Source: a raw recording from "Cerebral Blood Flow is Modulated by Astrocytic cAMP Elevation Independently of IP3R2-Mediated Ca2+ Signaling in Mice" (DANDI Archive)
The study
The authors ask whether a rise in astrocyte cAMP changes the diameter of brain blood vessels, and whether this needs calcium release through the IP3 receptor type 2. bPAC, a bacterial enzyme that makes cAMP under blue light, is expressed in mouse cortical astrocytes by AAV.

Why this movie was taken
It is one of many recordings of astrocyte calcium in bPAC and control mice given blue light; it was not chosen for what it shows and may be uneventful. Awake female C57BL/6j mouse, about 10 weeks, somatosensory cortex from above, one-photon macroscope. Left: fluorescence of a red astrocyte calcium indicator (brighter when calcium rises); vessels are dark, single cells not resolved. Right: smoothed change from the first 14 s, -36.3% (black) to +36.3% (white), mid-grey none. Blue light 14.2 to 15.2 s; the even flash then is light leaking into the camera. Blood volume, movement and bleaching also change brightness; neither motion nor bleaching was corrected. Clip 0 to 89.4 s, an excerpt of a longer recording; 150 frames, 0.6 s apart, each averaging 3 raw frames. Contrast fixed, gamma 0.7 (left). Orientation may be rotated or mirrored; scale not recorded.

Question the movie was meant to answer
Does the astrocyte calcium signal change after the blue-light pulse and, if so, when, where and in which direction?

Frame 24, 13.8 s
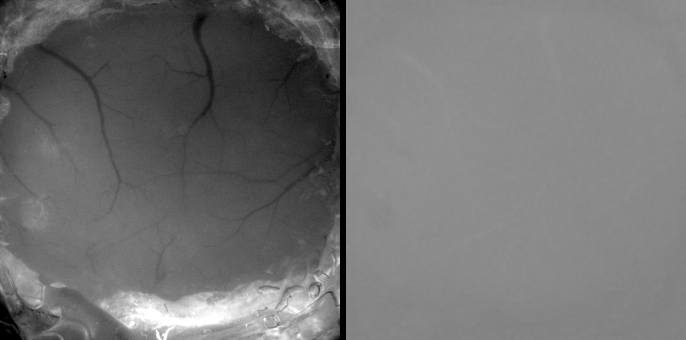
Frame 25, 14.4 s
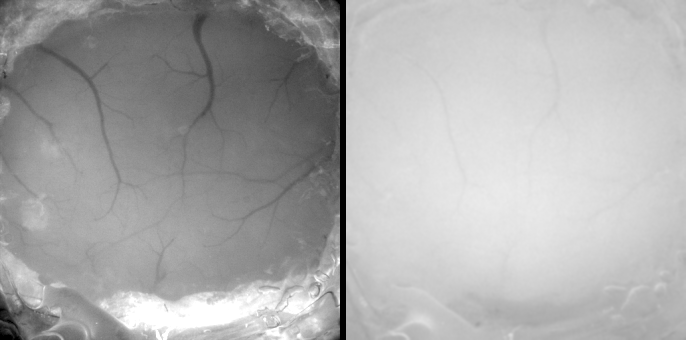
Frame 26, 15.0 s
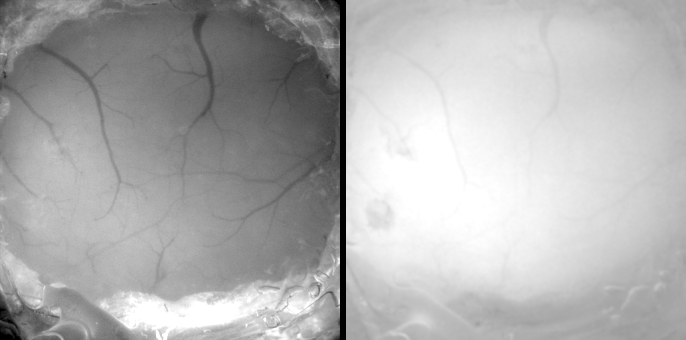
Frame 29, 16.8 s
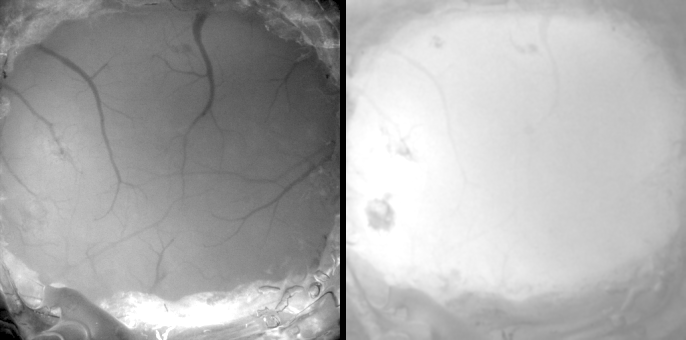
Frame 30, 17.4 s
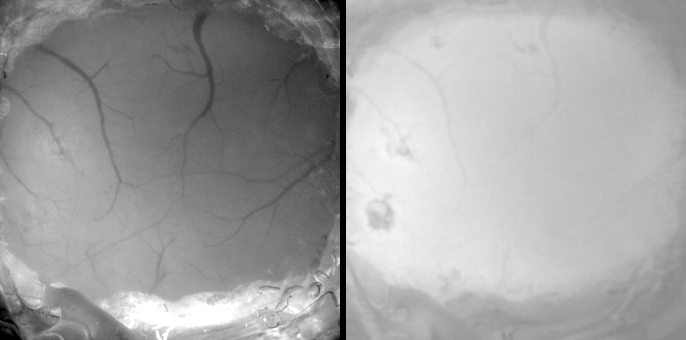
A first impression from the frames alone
The flash step does not behave like an even additive light leak: vessels and bright patches do not show the expected opposite contrast, and the tissue hardly steps down at light-off. Established: an even additive leak divided by resting brightness should look larger over dark vessels and smaller over bright patches. Seen: at 14.4 s vessels rise less than tissue, and the bright patches are hardly visible until 15.0 s. When the light ends, the bone rim loses only a few percent and the tissue stays near 20% or more. Inference: much of the sub-second jump may scale with local fluorescence, as with blue excitation or photoactivation of the indicator or very fast calcium entry; or the leak is reflected light already shaped by haemoglobin. This matters because it decides how much of the earliest response can be recovered.

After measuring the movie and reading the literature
Blue flash leak is real and vessel-shaped
In six of six recordings the jump in brightness when the blue light comes on carries the dark outline of the blood vessels, but in the one mouse filmed three times it stays nearly the same size while the dye's resting glow changes a lot, so it looks like stimulation light or the glow that light excites, with a calcium rise hiding its end.

Three tests this claim needs could not be run: single raw frames at light-on and light-off, cortex without indicator, and blue light alone. Where the light comes from is therefore inferred.

The first reader noticed that the flash does not look like an even wash of stray light. That is confirmed. In the main movie vessels step up by 812 raw units and adjacent tissue by 981. The local slope of step on resting brightness is 0.465, against at most 0.034 before the pulse, and it is positive in six of six movies, the one control included. Two of two bright patches step slightly more than their surround, and look dark only later because the tissue around them goes on rising.

The inference that much of the jump scales with indicator fluorescence is not supported as the main cause. One mouse was filmed three times with central-tissue baselines of 4507, 5515 and 7055 units; the step was 1023, 1109 and 1131. Scaling predicted an increase of 576 between the dimmest and brightest; 108 was seen. This is one mouse, and the small remainder does follow baseline. The simplest reading is blue light, or a glow it excites, leaving the brain through blood-filled vessels, which was the reader's own last alternative.

The missing step-down has a separate cause in most of the evidence. In the one control, 84% of the rim step and 68% of the tissue step is gone by frame 27. An added test fitted each frame as leak pattern plus calcium pattern. From frame 26 to 27 the leak part falls from 0.40 to -0.02 in the control, and from 0.44 to -0.02 and 0.40 to 0.17 in two other bPAC mice, while the calcium part rises. So the leak ends, under a growing calcium signal.

The main mouse is less clean. On its rim 0.23, 0.39 and 0.55 of the leak pattern remain at frame 27 in the three recordings, fading to 0.09-0.21 by frame 29, and its tissue fits are noisy. The residue is larger where the calcium response is larger, which suggests imperfect separation; a decaying photoproduct of the indicator, known for R-GECO1, is not excluded. Averaging three raw frames blurs the edge at frame 26 but does not explain frame 27.

The source paper could not be opened, and the record calls the flash even. The nearest paper opened, PMC3586699, already describes and subtracts blue-excited background in a red channel. What is left is a technical point: in these files the leak needs a map, not one number, to subtract it. I score it low.

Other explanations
(a) Most of the jump scales with current indicator fluorescence. For: positive local slope in 6 of 6 movies. Against: near-constant step in 3 recordings of 1 mouse. A brighter 560 nm lamp in the earlier recordings could imitate that; fine rim contrast rises only 1.3-1.4 fold against 2.6-2.9 in tissue, so a lamp change alone does not explain it. About 9%.

(b) Photoactivation of the indicator as main cause. For: known for R-GECO1 (decay 0.6-1 s); the decaying rim residue in the main mouse. Against: leak pattern near 0 by frame 27 in the control and near 0 to 0.17 in two other bPAC mice. The indicator's name is not recorded. About 9%.

(c) Very fast calcium entry as main cause. Against: a 912-unit step in the control, and steps of 1012 and 1005 where the frame-29 response is 1056 and 3706. About 5%.

(d) A truly even leak. Rejected by vessel slope in 6 of 6. About 1%.

(e) Movement or blood volume. A jump within one displayed frame on tissue and rim alike argues against; neither was corrected. About 4%.

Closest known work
Nearest: PMC3586699 (opened, passages read). Blue pulses add tissue autofluorescence to the red channel, which was subtracted, and photoactivate R-GECO1. Same class of artefact; differs in being purified protein, cultured cells and worms, with no vessel pattern.
PMC10487464 (opened, passages read): thinned-skull red macroscopy with a 465 nm LED and 560/40, 630/75 nm filters; the passages read do not analyse the leak's shape.
PMC13167472 (opened, passages): jRGECO1a and RCaMP3 photoswitch in blue light.
PMC13469994 (opened, passages): review of bleed-through; recommends stimulation-light-only calibration.
PMC5290324 (opened, passages): blue light alone dilates vessels; not a within-frame step.
Left as new: only the measured vessel-shaped pattern of the leak in these files, a technical detail.

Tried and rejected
Even leak: rejected by the local slope against light-free frame pairs. Direct on/off maps in bPAC movies: not clean, since calcium rises through light-off (fine tissue r 0.22, -0.40, -0.54, -0.11, 0.50); replaced by the two-pattern fit, which is clean in the control and two other bPAC mice but weak in the main mouse. Large-scale regression within a recording cannot separate shared illumination from fluorescence. Camera offset is unknown; subtracting one would only raise the step expected under scaling, so the constant-step result is conservative.

Could processing have produced it? Averaging 3 raw frames blurs light-off, as frame 26 (15.0-15.4 s) mixes lit and unlit frames: leak coefficient 0.40-0.44 in the three cleaner movies. It does not create the vessel pattern or the missing fall at frame 27, which starts at 15.6 s. Gamma and contrast were inverted and clipped pixels dropped; the smoothed, clipped right panel was not used for the steps. 8-bit display and resizing add noise. The excerpt begins after 255 raw frames, so earlier bleaching is unseen.

